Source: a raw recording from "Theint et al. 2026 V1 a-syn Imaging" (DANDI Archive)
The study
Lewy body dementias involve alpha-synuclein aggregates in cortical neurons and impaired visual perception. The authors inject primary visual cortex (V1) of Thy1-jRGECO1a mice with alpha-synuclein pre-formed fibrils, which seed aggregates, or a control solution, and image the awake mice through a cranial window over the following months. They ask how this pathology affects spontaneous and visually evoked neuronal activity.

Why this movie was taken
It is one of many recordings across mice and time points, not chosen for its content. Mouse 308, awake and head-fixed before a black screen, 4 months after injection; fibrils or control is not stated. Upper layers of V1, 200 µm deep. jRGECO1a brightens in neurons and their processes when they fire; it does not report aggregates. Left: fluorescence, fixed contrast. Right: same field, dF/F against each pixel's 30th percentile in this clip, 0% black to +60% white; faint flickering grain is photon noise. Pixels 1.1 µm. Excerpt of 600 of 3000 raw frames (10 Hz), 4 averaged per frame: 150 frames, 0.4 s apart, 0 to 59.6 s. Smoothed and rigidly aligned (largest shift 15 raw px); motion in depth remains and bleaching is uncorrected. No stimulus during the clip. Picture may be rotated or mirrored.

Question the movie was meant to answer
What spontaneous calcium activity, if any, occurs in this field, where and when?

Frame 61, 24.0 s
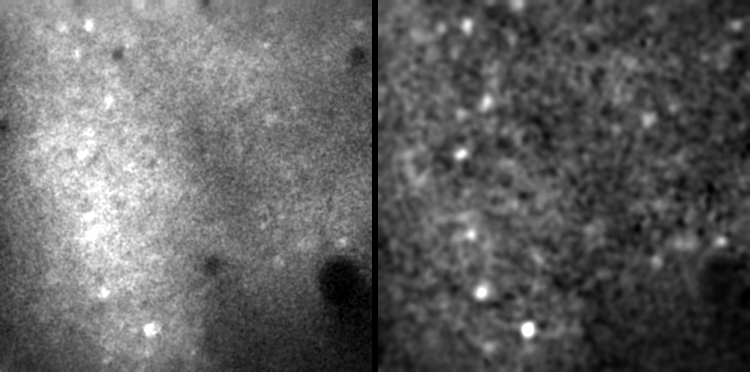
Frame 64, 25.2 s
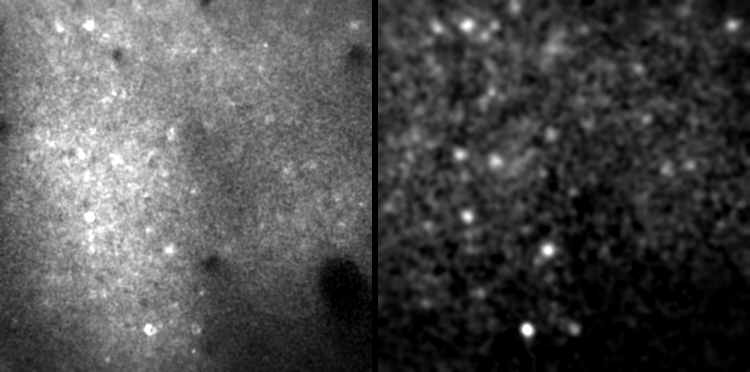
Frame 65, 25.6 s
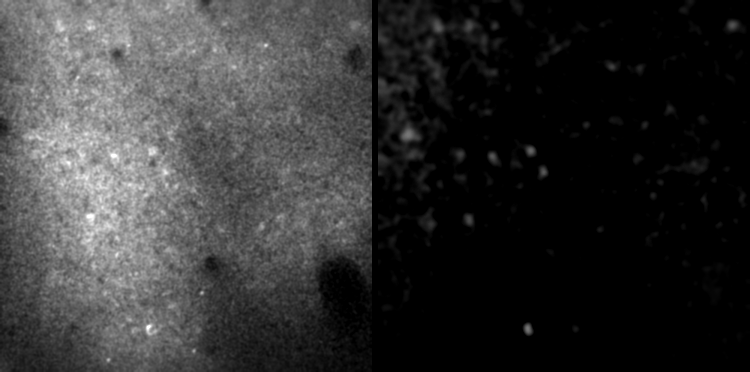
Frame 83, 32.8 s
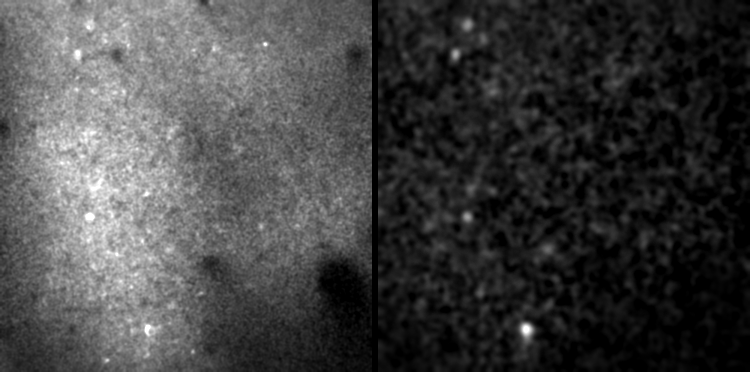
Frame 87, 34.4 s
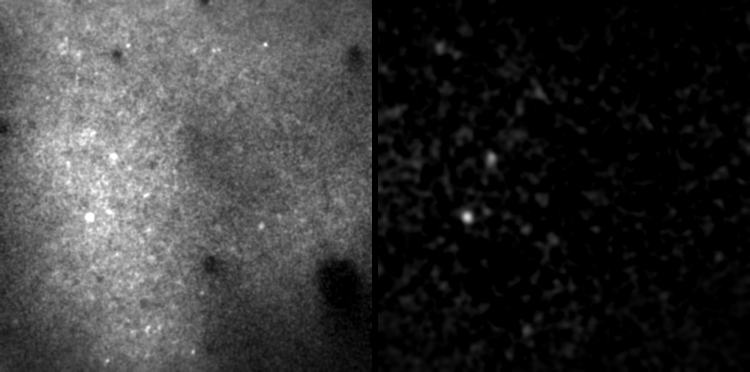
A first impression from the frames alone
One soma turns on during the first raised state and stays intermittently active for about 30 s. Seen: this soma was a dim ring for most of the first 20 s and became bright at 23.6 s. It strengthened at 34.0 s while the neuropil fell, and it waxed and waned at 35.6, 38.8, 42.0 and 49.2 to 49.6 s. It is still above its surroundings at 54.4 s, later than the summary stated. When strong it looks like a filled disc, whereas the lower-edge neuron stays a ring while active. Known: jRGECO1a in these mice halves in about 0.15 s, so one burst cannot last this long, and nuclear filling by calcium indicators is often treated as a sign of an unhealthy cell. Inference: this may be irregular persistent spiking, or slow failure of calcium clearance in a stressed neuron. A lasting small depth change that moved the plane from the nucleus to the soma cap would also turn a ring into a disc.

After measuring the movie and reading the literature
One neuron flickers on and off for 30 seconds
After a brief movement and a shared rise in brain activity, one neuron in a mouse's visual cortex brightened repeatedly for about half a minute, dimming quickly between most of the brightenings, which looks more like ordinary irregular firing than a sick cell, although its centre stayed somewhat brighter than before.

Untested first: no z-stack, unclipped full-rate trace, behaviour record, treatment or aggregate signal is available, so spiking, its trigger and any link to synuclein are inferred or unknown. This is one cell in one minute of one recording.

The cell does become more active after the field-wide event at 22-25 s. Its contrast averages 25-29 units before and 98, 83 and 62 in three later epochs, against a noise SD of 12. The step of 60 is matched by none of 161 quiet bright features and none of 119 other active sites.

Three details of the first reading fail. The cell was already active in the opening frame and at 16.4 s. The ring-to-disc change is absent: averaged over the early clip, the cell is centre-peaked already, unlike the lower-edge neuron. The flat disc is largely display clipping, complete at 23.6-25.2 s and about half of core pixels later.

The activity is intermittent: fourteen runs, most under 2 s, longest 4 s. In 11 of 14 gaps, or 8 of 11 outside movement, contrast re-enters its early range, mostly within one 0.4 s frame. Since Thy1-jRGECO1a halves in 0.11-0.18 s, this fits repeated calcium entry with working clearance. Measurements against: only 4 of 14 gaps reach the early median, two of them during movement, and the core is above its early median in 81 of 85 late frames. Closely spaced spiking would leave such a floor, and a slow calcium component would too. The clipped data cannot separate them, so clearance failure is unlikely rather than excluded.

Focus was tested. The quiet-feature pattern shifted slightly and lastingly after the movement (r 0.97 to about 0.92), so a small plane change is likely and may enlarge the step; four of eight hand-picked active somata also rose. But across 119 active sites only four rose and three fell by more than 20 units, focus is the same in bright and dim frames, and static features explain 9% of the late variance against 71% of the focus score. Focus does not make the flicker.

A second cell, (54,77), is nearly as persistent, and bursting somata appear in both other recordings of this mouse, but not among the top sites of the other two mice. Nearest known is Okun 2019: single-neuron firing in awake mouse cortex changes over tens of seconds with arousal. Nothing clearly new remains. The source preprint could not be read.

Verdict: real activity, most likely ordinary irregular firing; nuclear filling and cell stress are not supported.

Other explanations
(a) A small lasting change of focal plane makes much of the step: about 15%. For: the pattern of 315 quiet features matches the first epoch less well after the movement (r 0.966 before, 0.91-0.93 after), and static features explain 29% of this cell's variance over the whole clip. Of eight hand-picked somata, four also rose by more than 20 units (157,113; lower ring; 54,77; 24,89) and four stayed level (these were picked because they are active). Against: across all 119 other active sites only 4 rise and 3 fall by more than 20, median -0.2; 0 of 161 quiet features match the step; static features explain 9% of late variance against 71% of the focus score; on/off frames do not differ in focus. The out-of-plane structure of this one soma cannot be tested without a z-stack.
(b) Slow or failing calcium clearance: about 7%. For: raised core floor (81 of 85 late frames) and 10 of 14 gaps not reaching the early median. Against: mostly fast falls and two clean returns to baseline.
(c) Nuclear filling / unhealthy cell: about 3%. Disc mostly clipping, no change of profile; the transgene has a nuclear export signal and no nuclear filling was seen in these lines. A section through the soma cap, or blur at 200 µm, also gives a centre-peaked profile.
(d) Bleed-through from a neighbour or neuropil: about 3%. Late r is -0.18 for neuropil, -0.16 and 0.14 for the two cells below, but 0.37 for (157,113).

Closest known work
Nearest, opened (passages): PMC6458908, Okun 2019. Firing of single neurons in awake mouse cortex varies over tens of seconds, largely with arousal, and a cell can differ from the local population on slow timescales. Same: slow change in one cell, independent of its surroundings. Differs: electrophysiology, mainly prefrontal, hours long. Left as new: nothing beyond one example in V1 seen with calcium imaging; the raised core floor is not explained by it but is too clipped to claim.
PMC6181368, Thy1-jRGECO1a mice (opened, passages): half-decay 110-180 ms by line, nuclear export signal, no nuclear filling, lysosomal accumulation. Same indicator; visually evoked rather than sustained spontaneous activity in the passages read.
PMC8643497, Blumenstock 2021 (opened, passages): layer 2/3 imaging in awake fibril-injected mice. Differs: striatal seeding, somatosensory cortex, population measures.
PMC11733020 (abstract only): hyperexcitable aggregate-bearing motor cortex neurons; no link possible here.
PMC7318612 (abstract only): z-motion artefacts in awake imaging, relevant to rival (a).

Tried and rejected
Could processing have made it? Lateral alignment: residual over 1.5 px only at frames 58 and 132. Contrast clipping: yes, it makes the flat disc and hides peaks. Four-frame averaging and smoothing: cannot create the bursts but hide decay times and may merge spikes, raising the floor. Right-panel dF/F: zero in many late frames and its baseline comes from an active clip, so the left panel was used. Excerpting: only 600 of 3000 raw frames, and the cell was already active in frame 1, so rarity over the session is unknown. Dimensional focus checks: checks. Confusion with the pair at 13.6 s: different position, target contrast -25. Registration to other mouse-308 sessions failed. Movie-wide 'on' fractions were not used for group comparison, because some top sites were slow drift of bright dots. My earlier statement that whole-soma contrast has no raised floor was too strong and is withdrawn. Not run because impossible here: z-stack match, full-rate unclipped trace, behaviour record.

